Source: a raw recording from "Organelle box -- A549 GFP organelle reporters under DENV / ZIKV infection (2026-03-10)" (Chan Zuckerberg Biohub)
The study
Live A549 human lung adenocarcinoma cells, each well carrying one GFP-tagged organelle marker (NPM1, H2BC21, ACTB, SLC3A2 or G3BP1), were imaged in 3D every 6 h on a spinning-disk confocal, in two uninfected wells, one Dengue-virus well and one Zika-virus well per marker. The collection allows organelles and cell shape to be compared over time with and without infection.

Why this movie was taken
It is one uninfected control field (well A2), one of 31 control fields for this marker; nobody chose it for what it shows. Left: GFP-tagged H2BC21, a histone marking chromatin, as the archive's maximum projection, which may not span the cells' whole depth. Right: label-free phase of the same field, one plane, reconstructed from brightfield. Scale 0.353 µm per pixel. Four frames, at 0, 6, 12 and 18 h after the first; cells can move, divide or detach unseen between them. Fluorescence is shown at fixed contrast with gamma 0.7, and the brightest parts can saturate. Bleaching, drift and focus are not corrected. Virtual-stain channels are not shown.

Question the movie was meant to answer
Without virus, what do the chromatin, number, shape and position of A549 cells look like over 18 h, as a baseline for the infected wells?

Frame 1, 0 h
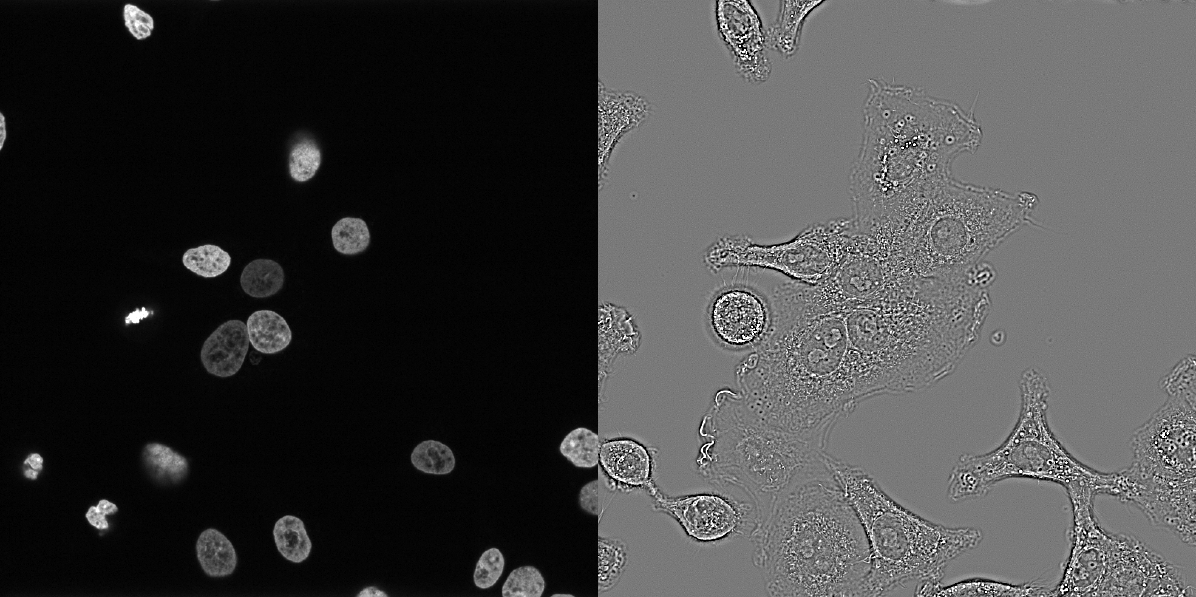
These A549 cells are lung carcinoma cells that adhere, migrate and proliferate. GFP-H2BC21 is built into nucleosomes, so its signal follows DNA packing: fine-textured in interphase, dense when chromosomes condense, and low in nucleoli, which probably account for many of the dark holes in the nuclei. Phase adds the cell bodies and edges. With no virus added, the series asks how much division, movement and change in nuclear shape occurs anyway, the baseline for judging Dengue and Zika wells.

The population is cycling now. Most cells are in interphase, with smooth oval nuclei in a thinly spread island or in angular, elongated neighbours. One cell beside the island has rounded up, still tethered by fine retraction fibres, and its chromatin forms a compact, saturated bar, as expected of a metaphase plate seen edge-on. Below it, two cells joined by a thin bridge each hold a small, bright, lobed nucleus; they are probably sisters finishing cytokinesis while their chromatin decondenses, though the division itself was not seen. A faint small body beside two touching nuclei may be a micronucleus from an earlier segregation error. Nuclei differ in brightness, probably through reporter level as well as compaction, so brightness alone cannot stage them; the blurred ones probably lie partly outside the projected depth.

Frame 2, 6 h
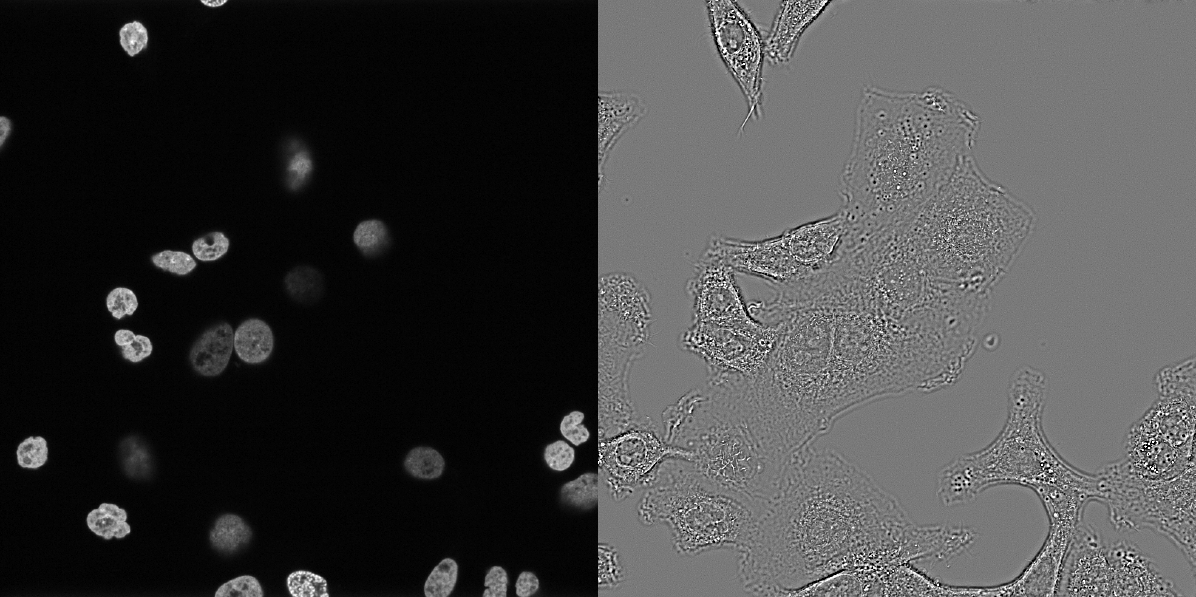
The uninfected population has kept dividing, and its new daughters are rebuilding interphase nuclei. The metaphase cell has given way to two bright nuclei in two adjoining cells that have lost the rounded shape and spread against the island, so it has probably completed division and its daughters have re-adhered. One daughter's nucleus has a side lobe, possibly from chromosomes enclosed unevenly as the envelope re-formed. The presumed sisters below have spread to different degrees, and their nuclei have grown by roughly half in projected area and opened dark, nucleolus-like holes. This supports recent mitosis followed by decondensation and nuclear import; their bridge is no longer visible, so they have probably separated. One sister's nucleus has rounded up almost fully while the other is still deeply lobed, so nuclei from one division can recover shape at different rates, without virus.

The elongated cell above and a nucleus at the right edge have each been replaced by a smaller, similarly bright pair, probably divisions missed between frames, although migration could contribute. A nucleus cut by the bottom edge has bright, coarse chromatin patches and a dense rim, as if it were condensing toward mitosis. Several spread cells' nuclei look dim and blurred, more likely from a focus shift than from chromatin loosening.

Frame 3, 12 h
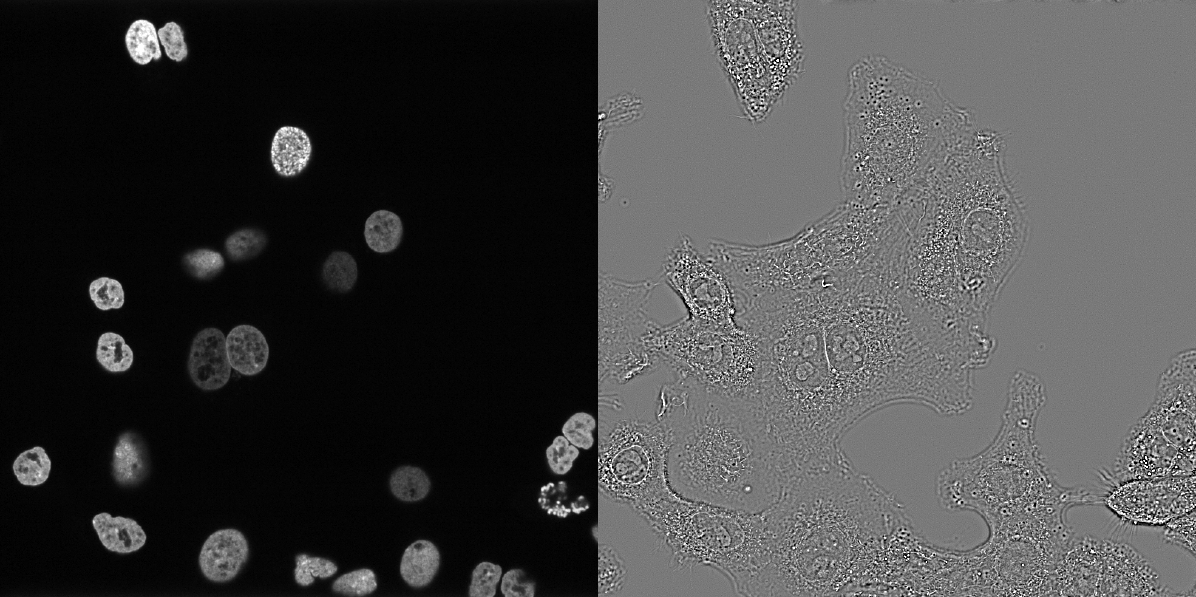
The uninfected cells are still cycling, and one has entered mitosis. At the right edge, an oval nucleus has become separate bright chromatin clumps lying along an open ring about as wide as an interphase nucleus. Its cell has drawn in and is sharply edged with retraction fibres, but is still elongated, so this is probably late prophase or early prometaphase, before full rounding, rather than apoptotic fragmentation. Another uninfected field shows the same ring of clumps in an unrounded cell, with two nuclei in its place six hours later. The nucleus high in the island is now bright and coarsely speckled while its cell stays flat. It may be in late G2 or early prophase, although sharper focus contributes. At the top edge, the resident nucleus has grown from about 130 to 200 µm² and brightened, as expected if its DNA has replicated; the nucleus now beside it probably migrated in, since a neighbour's was already entering there. Along the bottom, two small, irregular nuclei lie where a speckled one was, possibly another division missed between frames.

Earlier daughters keep maturing: the side-lobed nucleus is now larger with only a notch, so the irregularity is easing. The elongated pair has flattened into the island, its nuclei now blurred. Other island nuclei have sharpened, supporting focus as the cause of their earlier dimness.

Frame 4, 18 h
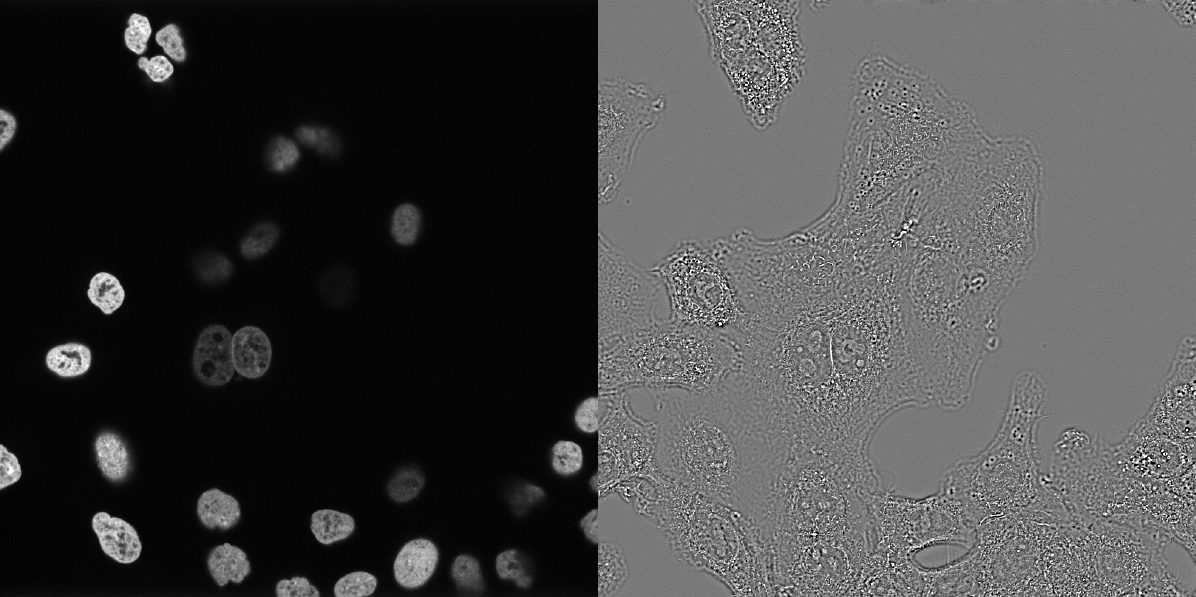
The uninfected population is still dividing, and the new daughters are settling back into the sheet. The coarsely speckled nucleus high in the island has been replaced by two smaller nuclei under a still-flat cell layer, supporting late G2 or early prophase at 12 h. Along the bottom, a large oval nucleus has given way to two smaller, scalloped ones, and the top pair has become three as its larger nucleus was apparently replaced by two; both are probably divisions missed between frames. One top nucleus carries a small bud, possibly a segregation or envelope-reassembly irregularity.

The cell that was entering mitosis is no longer compact, and spread cytoplasm now joins that area to the neighbouring sheet. It probably exited mitosis, but its daughters cannot be assigned confidently among the nearby nuclei.

The notched daughter has become a smooth oval and moved away from its sister, while another nucleus keeps its lobe, so irregularities here can resolve or persist without virus. The touching nuclei remain paired, with the faint micronucleus-like body still beside them, perhaps in one binucleate cell. One island nucleus has nearly vanished from the chromatin signal although phase still shows its outline, so the cell is present and its nucleus has probably left the projected depth rather than been lost.

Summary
Uninfected A549 cells adhere, spread, migrate and divide. GFP-H2BC21 follows their DNA as chromosomes compact for mitosis and loosen again in daughter nuclei. At 0 h one rounded cell held a metaphase-like chromatin bar, and two joined cells with small lobed nuclei were probably finishing division. By 6 h the rounded cell had been replaced by two spread cells, and the earlier pair had separated and begun to spread, with nuclei about half as large again, one nearly round and one still lobed. At 12 h one compact cell was probably in late prophase or early prometaphase, while a coarsely speckled nucleus was replaced by two nuclei by 18 h, which suggests it had been in late G2 or early prophase. Several other single nuclei gave way to pairs, probably through divisions missed between frames. Visible nuclei, including those cut by the edge, numbered about 21, 25, 25 and 31, with edge crossings contributing. Meanwhile the cells spread and joined, so the separate lower groups had merged into a nearly continuous sheet by 18 h.

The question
The movie answers the question partly. Without virus, most nuclei are smooth ovals with textured chromatin and dark, probably nucleolar holes, but mitotic figures (0 and 12 h) and lobed or budded nuclei (in every frame) also belong to the baseline. Number rises overall, with no net gain between 6 and 12 h, and cells move between all frames. Rounding at 0 h and compaction at 12 h accompany mitosis, so neither alone indicates infection. No clear cell death was seen, though losses between frames could be missed. Three other uninfected fields, one from this well and two from the other, also show mitotic figures and irregular nuclei, some more strongly lobed than here. Six-hour gaps, edge crossings and changing focus prevent reliable division rates, lineages or chromatin measurements; the remaining control fields are needed.

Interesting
1. Two touching nuclei stayed paired for 18 h, with a faint micronucleus-like body beside them, without visible mitosis while neighbours probably divided. They may share one binucleate cell, perhaps after failed cytokinesis, or belong to adjacent cells. The phase line between them runs mainly along their contact, so it could be abutting envelopes or a cell boundary; their GFP differs about 2.5-fold at 0 h and 1.7-fold at 18 h, which a shared cytoplasm would not obviously produce. Confidence is low. A membrane marker, DNA content and EdU would test this.

2. After probable mitoses, one side-lobed daughter nucleus became notched, then smooth, while another stayed lobed. Envelope re-formation may leave irregularities that growth or spreading sometimes corrects. Confidence is moderate for the shapes, low for the cause. Imaging lamin and H2B every few minutes, with segregation errors scored, would test it.

3. Nuclei in broadly spread island cells are often dimmer than those in compact cells, but not always: the speckled island nucleus at 12 h was as bright as compact cells' nuclei while its own cell stayed flat. Flattening could dilute chromatin signal, or reporter level could differ between lineages; cell-cycle stage, focus and projected depth also contribute. Confidence is low. Full-depth integrated GFP, normalised to a DNA dye and compared with cell area, would separate these.

